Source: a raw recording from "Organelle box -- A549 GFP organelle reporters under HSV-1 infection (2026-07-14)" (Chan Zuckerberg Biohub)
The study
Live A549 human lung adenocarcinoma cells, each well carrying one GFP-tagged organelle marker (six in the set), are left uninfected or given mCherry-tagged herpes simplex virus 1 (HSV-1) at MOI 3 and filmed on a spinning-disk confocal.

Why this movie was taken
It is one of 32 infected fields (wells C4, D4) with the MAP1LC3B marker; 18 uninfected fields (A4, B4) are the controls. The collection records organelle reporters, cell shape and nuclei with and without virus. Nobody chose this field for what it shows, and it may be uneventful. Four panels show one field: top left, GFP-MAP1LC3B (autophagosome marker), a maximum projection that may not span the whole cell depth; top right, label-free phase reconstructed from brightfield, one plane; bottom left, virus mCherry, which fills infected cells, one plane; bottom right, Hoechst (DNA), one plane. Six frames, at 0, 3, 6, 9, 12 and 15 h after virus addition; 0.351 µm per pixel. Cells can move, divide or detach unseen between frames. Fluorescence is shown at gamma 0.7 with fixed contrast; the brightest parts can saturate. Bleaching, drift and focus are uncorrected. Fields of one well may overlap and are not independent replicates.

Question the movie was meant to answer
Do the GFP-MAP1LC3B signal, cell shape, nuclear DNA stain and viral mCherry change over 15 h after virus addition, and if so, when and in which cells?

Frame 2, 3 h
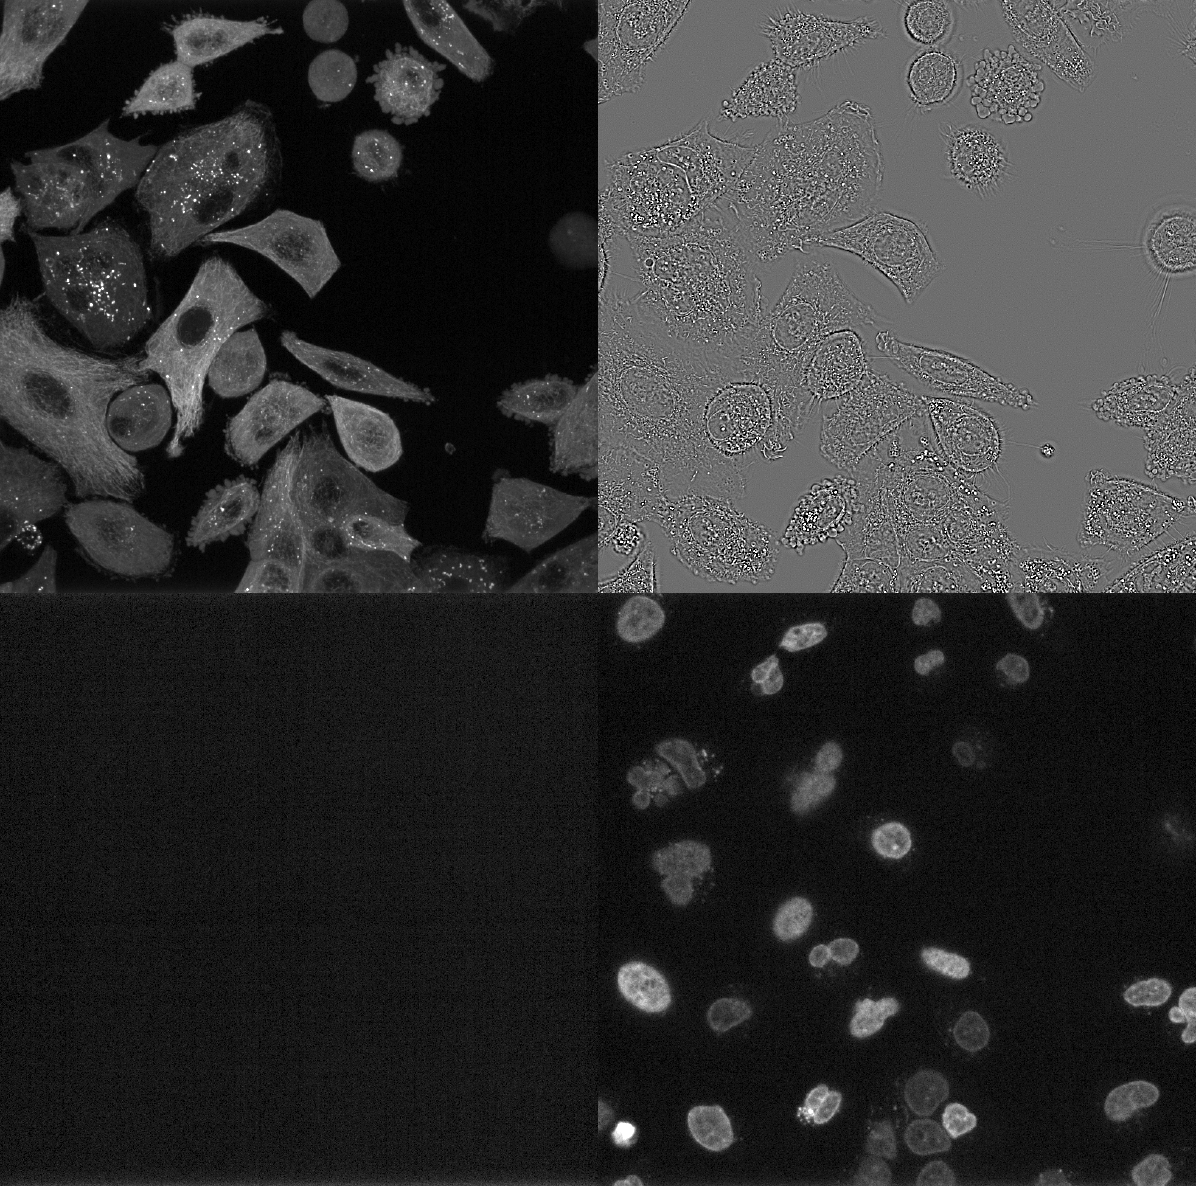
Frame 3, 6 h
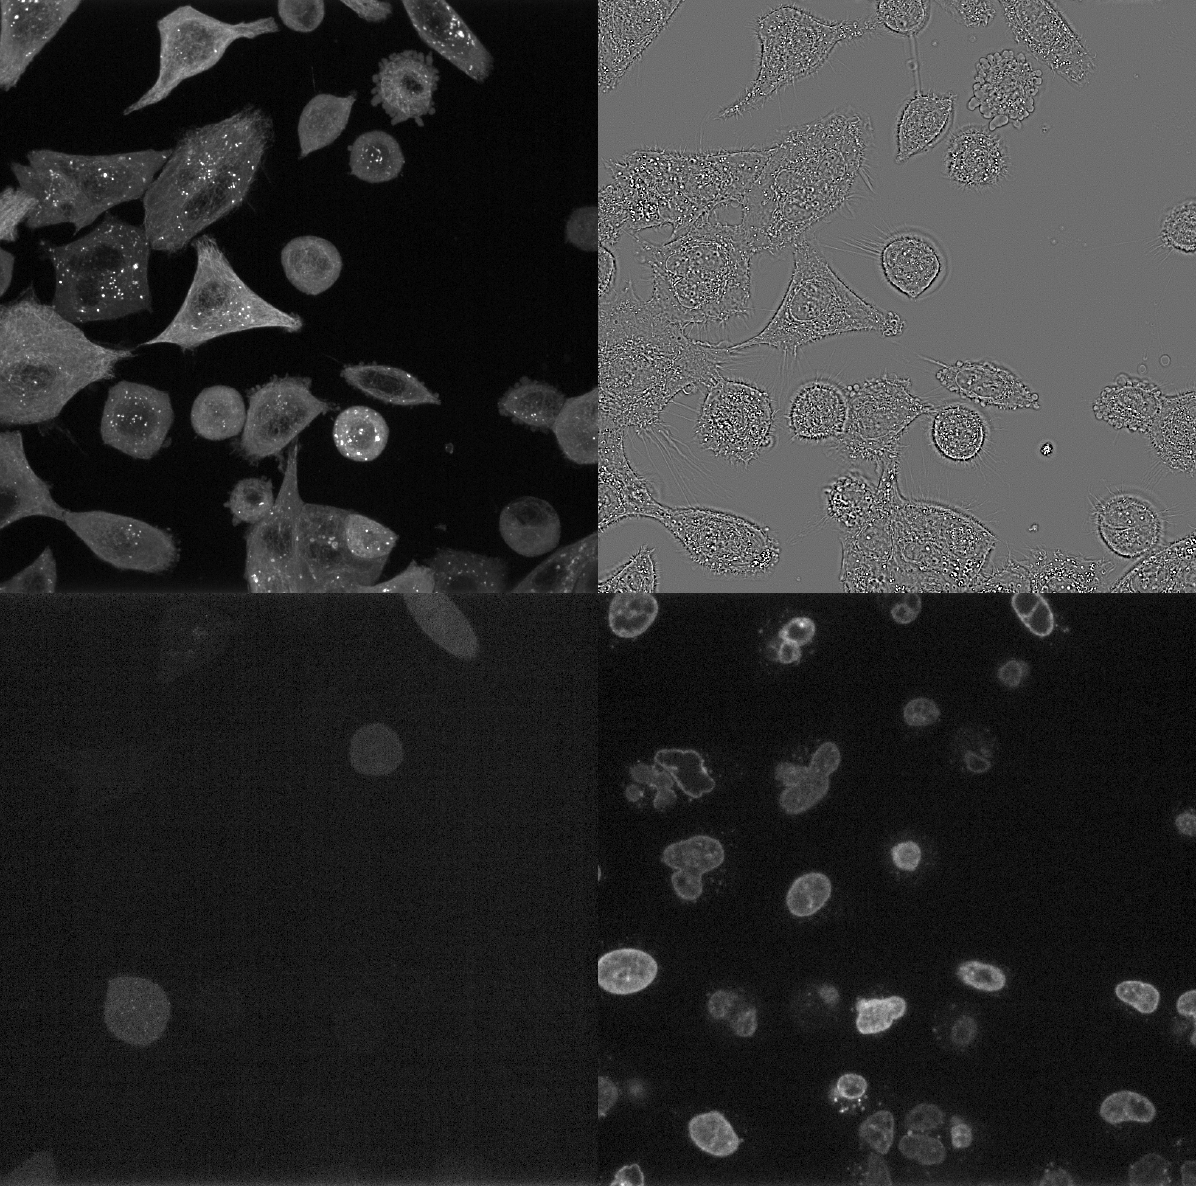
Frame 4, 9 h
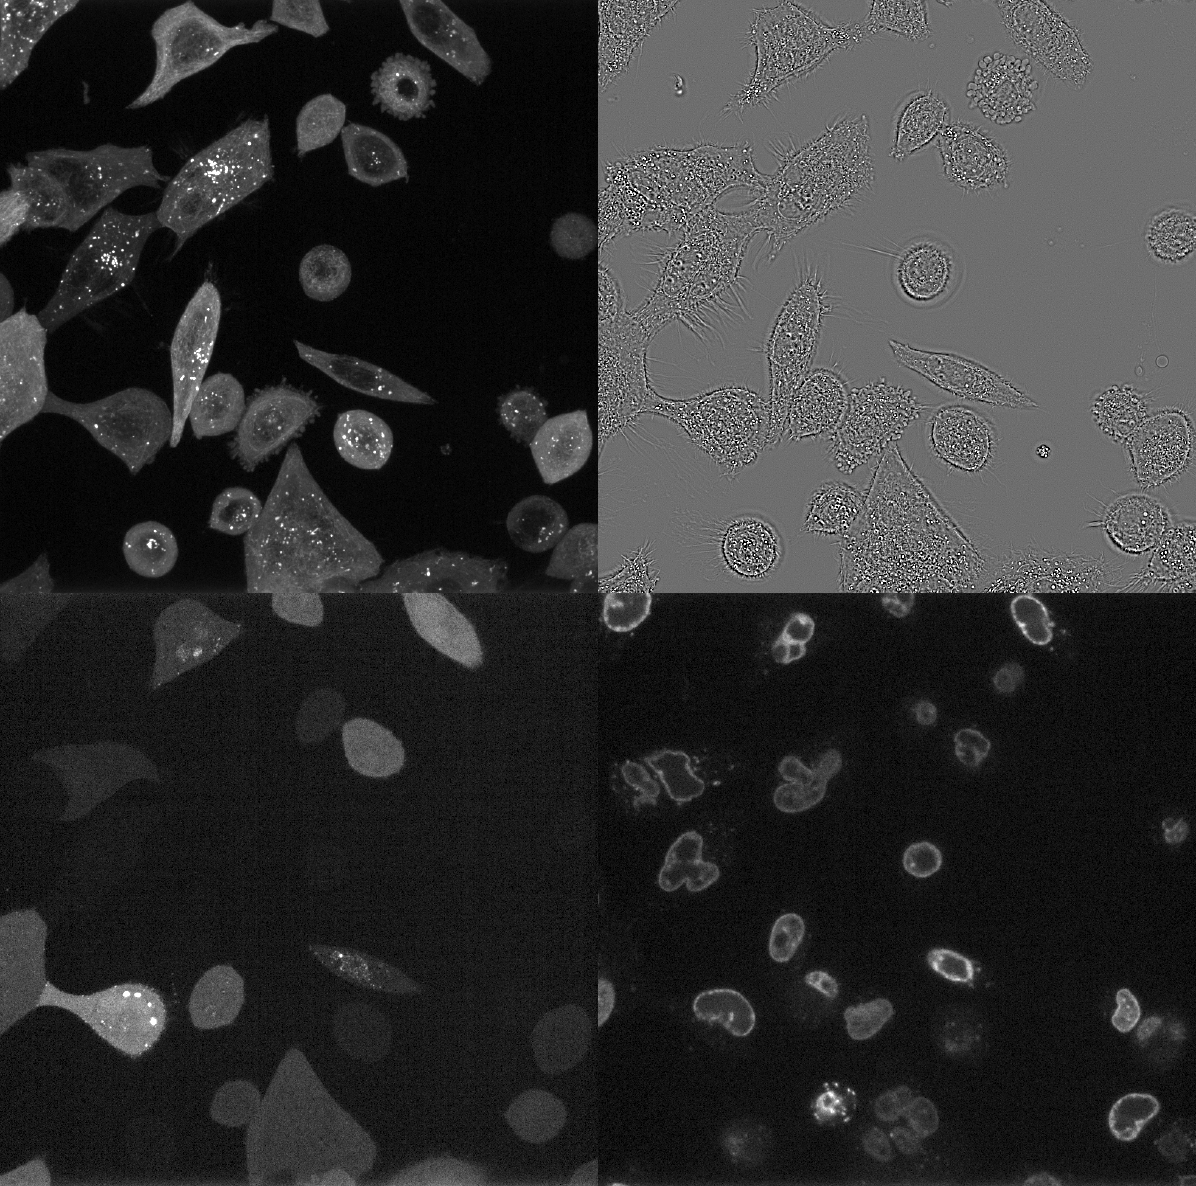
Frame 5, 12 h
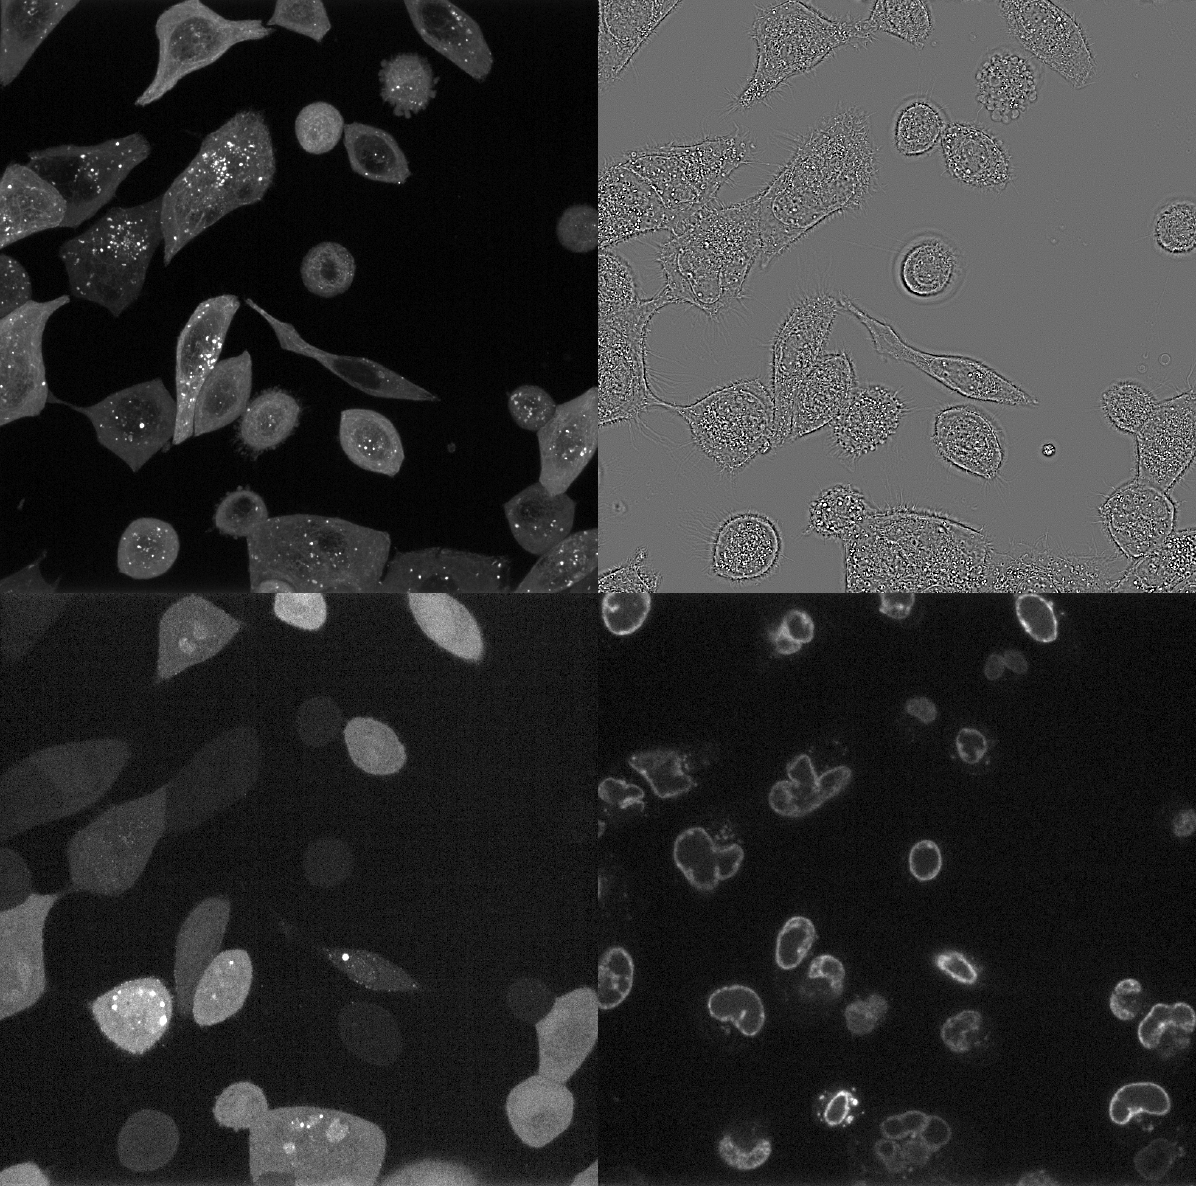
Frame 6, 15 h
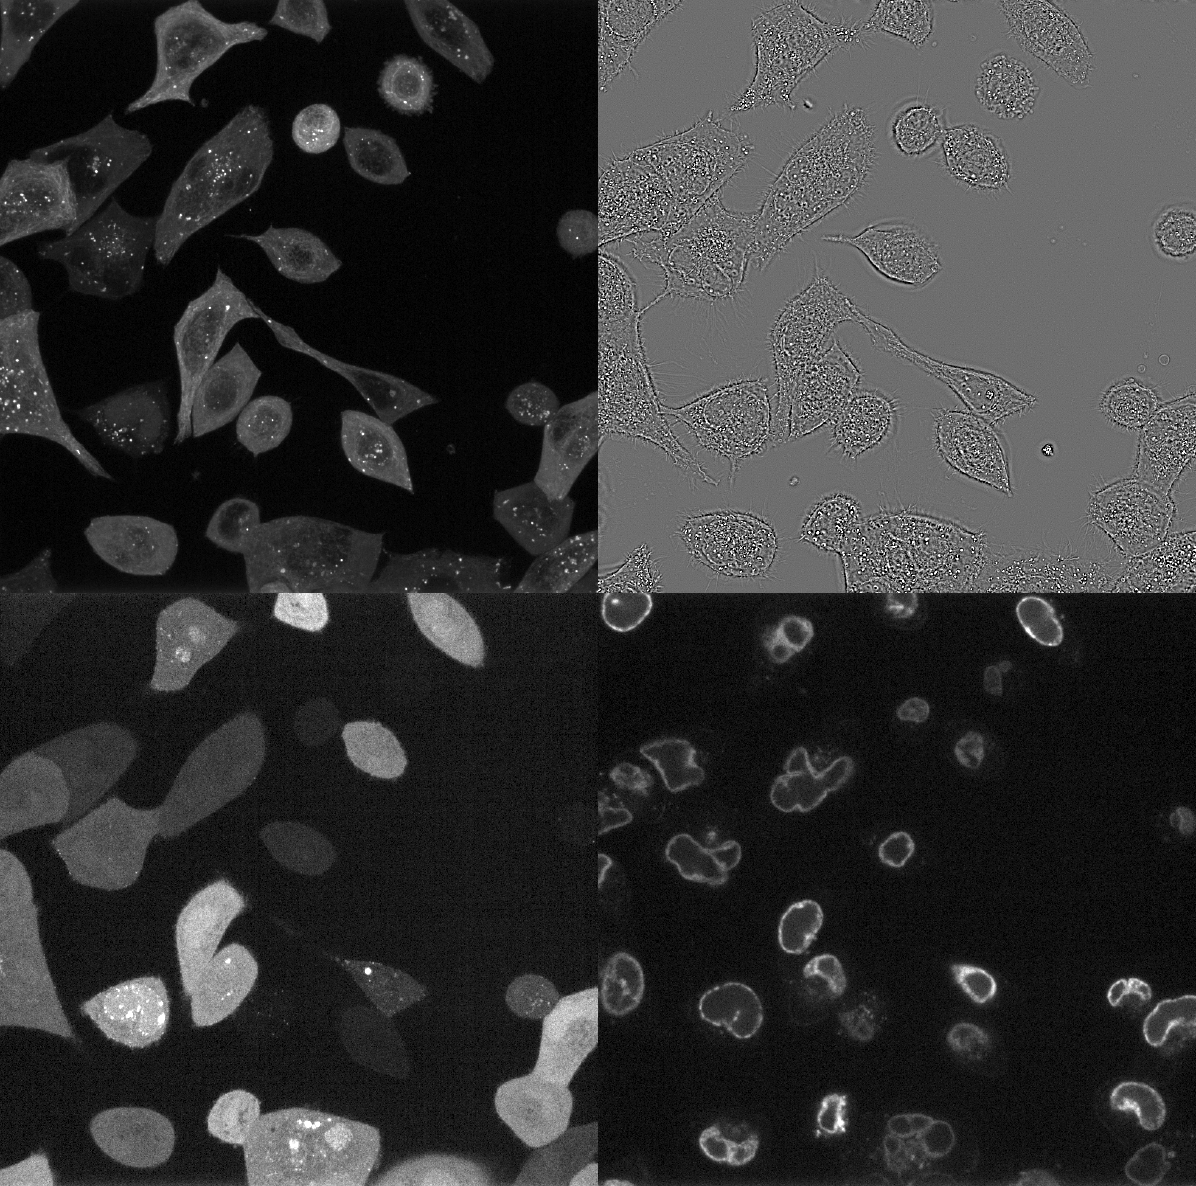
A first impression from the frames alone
Spindle cell may have acquired mCherry, and lost LC3 contrast, by joining its brighter neighbour. Seen: between 12 and 15 h the spindle cell goes from faint to about its neighbour's mCherry level. The two then form one continuous mCherry patch, while most bright LC3 puncta disappear from the spindle cell. The notes read this as a late viral block on autophagosome formation. Inference: fusion or a cytoplasmic bridge could equalise mCherry and redistribute LC3 in one step, without faster viral expression or an autophagy block. Against this, the cell outlines can still be told apart in LC3 and the neighbour's mCherry did not fall. Independent late expression with simple overlap therefore remains possible. HSV-1 glycoproteins are known to be able to fuse cells.

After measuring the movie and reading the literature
Touching infected cells brighten separately; no sign of fusion
In one pair of touching infected lung cells, the later one became brighter in viral colour than its neighbour, which also kept brightening, and a boundary in a second colour remained, so it most likely made its own viral protein instead of merging, although no direct test of merging is possible here.

Fusion cannot be tested directly here: there is no bleaching, membrane dye, short interval or known fused pair. What follows concerns one pair over one 3 h interval.

The first reader proposed that a spindle-shaped cell gained mCherry, and lost LC3 contrast, by joining a brighter infected neighbour. The events are real. Between 12 and 15 h the spindle brightens, the pair forms one mCherry patch, and bright LC3 puncta fall from 33 to 8.

But the spindle did not merely reach its neighbour's level. It went from 122 to 567, while the neighbour rose from 358 to 462. Passive sharing does not lift a recipient above a donor that is itself brightening. Mixing the 12 h signal would give about 207 in both; the values were 456 and 425, and the pair total rose 2.56-fold. These are single-plane values.

A boundary also remains. The mCherry step is small, but GFP is higher on the spindle side in 6 of 6 rows. Freely mixed soluble GFP-LC3 should have evened out (inference). The spindle nucleus already showed the infected-type rim and its own mCherry at 12 h.

Contact does not generally equalise cells: 34 of 36 unequal touching pair-intervals in four infected fields stayed unequal. The second exception, at the left edge of this field, counts partly against me: its red became equal while the brighter cell stayed flat. Yet its GFP step persisted, 71-84 against 151-222, so equal red alone does not show merging.

The gain of 435 was the largest of 59 comparable links; the next was 329. Fast gain did not need contact: above 200 in 4 of 17 isolated and 8 of 42 touching links, p=0.91. Why this cell was fastest is untested.

Puncta loss is seen, its cause is not. Four-fold falls occurred in 11 of 70 fast gainers and 31 of 222 uninfected links; fast gainers did lose more than other infected links, and the faintest-threshold count did not fall.

Could display or projection make this? The one-plane mCherry and changing shape may enlarge the rise, and overlap can join the patches. The GFP projection could hide or mimic a thickness difference at the border, so the GFP step is supporting, not decisive. Saturation touches only bright spots.

Variable onset and rate of HSV-1 expression are known (PMC6570482; PMC5671993); syncytia are described with mutations or drug treatment (PMC5962101). Nothing new is left beyond this pair. The record makes no claim.

Conclusion: independent late expression in a touching cell, about 90%; bridge plus own expression, about 4%; full fusion, about 2%; focus or shape as main cause, about 4%.

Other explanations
1. Full cytoplasmic fusion, about 2%. For: continuous patch and small red step, one further pair with matched red. Against: overshoot, neighbour still rising, GFP step in 6 of 6 rows.
2. Narrow bridge or partial/very recent fusion plus strong own expression, about 4%. For: nothing excludes it without bleaching or short intervals. Against: no visible bridge; own synthesis is still needed.
3. Focus or shape change as the main cause of the spindle's rise, about 4%; a minor contribution is likely. For: one-plane mCherry and changed outline, possible overlap of the cells. Against: neighbour in the same plane rose 1.3-fold and diffuse GFP was flat, though GFP is a projection and would not report a plane change well.
4. Late viral block of autophagosome formation for the puncta loss: cannot tell.

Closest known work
Nearest: PMC6570482 (passages opened): individual HSV-1-infected cells vary in timing of onset and rate of progression. Same: rate varies between cells. Differs: fibroblasts, ICP4-YFP, no LC3.
PMC5671993 (passages opened): mCherry HSV-1 in Vero, onset differs by more than 3 h at MOI 5. Same: asynchronous onset. Differs: nuclear mCherry, 12 h, no LC3.
PMC5962101 (passages opened): syncytia with syncytial mutations, or with wild-type virus plus salubrinal. Bears on the fusion prior.
PMC9655901 (passages opened): review, ICP34.5 binds Beclin-1 and inhibits autophagy. Bears on LC3 only.
PMC10901367, PMC7948757 (not opened; search openings).
Left as new: nothing beyond this individual pair in A549.

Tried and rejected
Conserved mixing: rejected. Contact speeds mCherry gain: no difference, 17 isolated vs 42 touching. Touching usually equalises mCherry: no, 34 of 36 stay unequal; the brighter partner fell by more than 10 units in 1 of 36 (C4_10, 721 to 660, its dim partner 73 to 85). Second near-equal pair followed up: GFP step retained, but cut by the image edge and its brighter partner was flat (238 to 237), as sharing could also give. LC3 loss follows fast mCherry gain: median log2 changes -0.48, -0.15, -0.57 (fast, other infected, uninfected); no excess over uninfected, although fast gainers did fall more than other infected links; the measure does find the spindle (169,943 to 40,188). Limits: crude nuclear linking and watershed contacts, some contacts may be false, hand outlines, fields of one well may overlap.

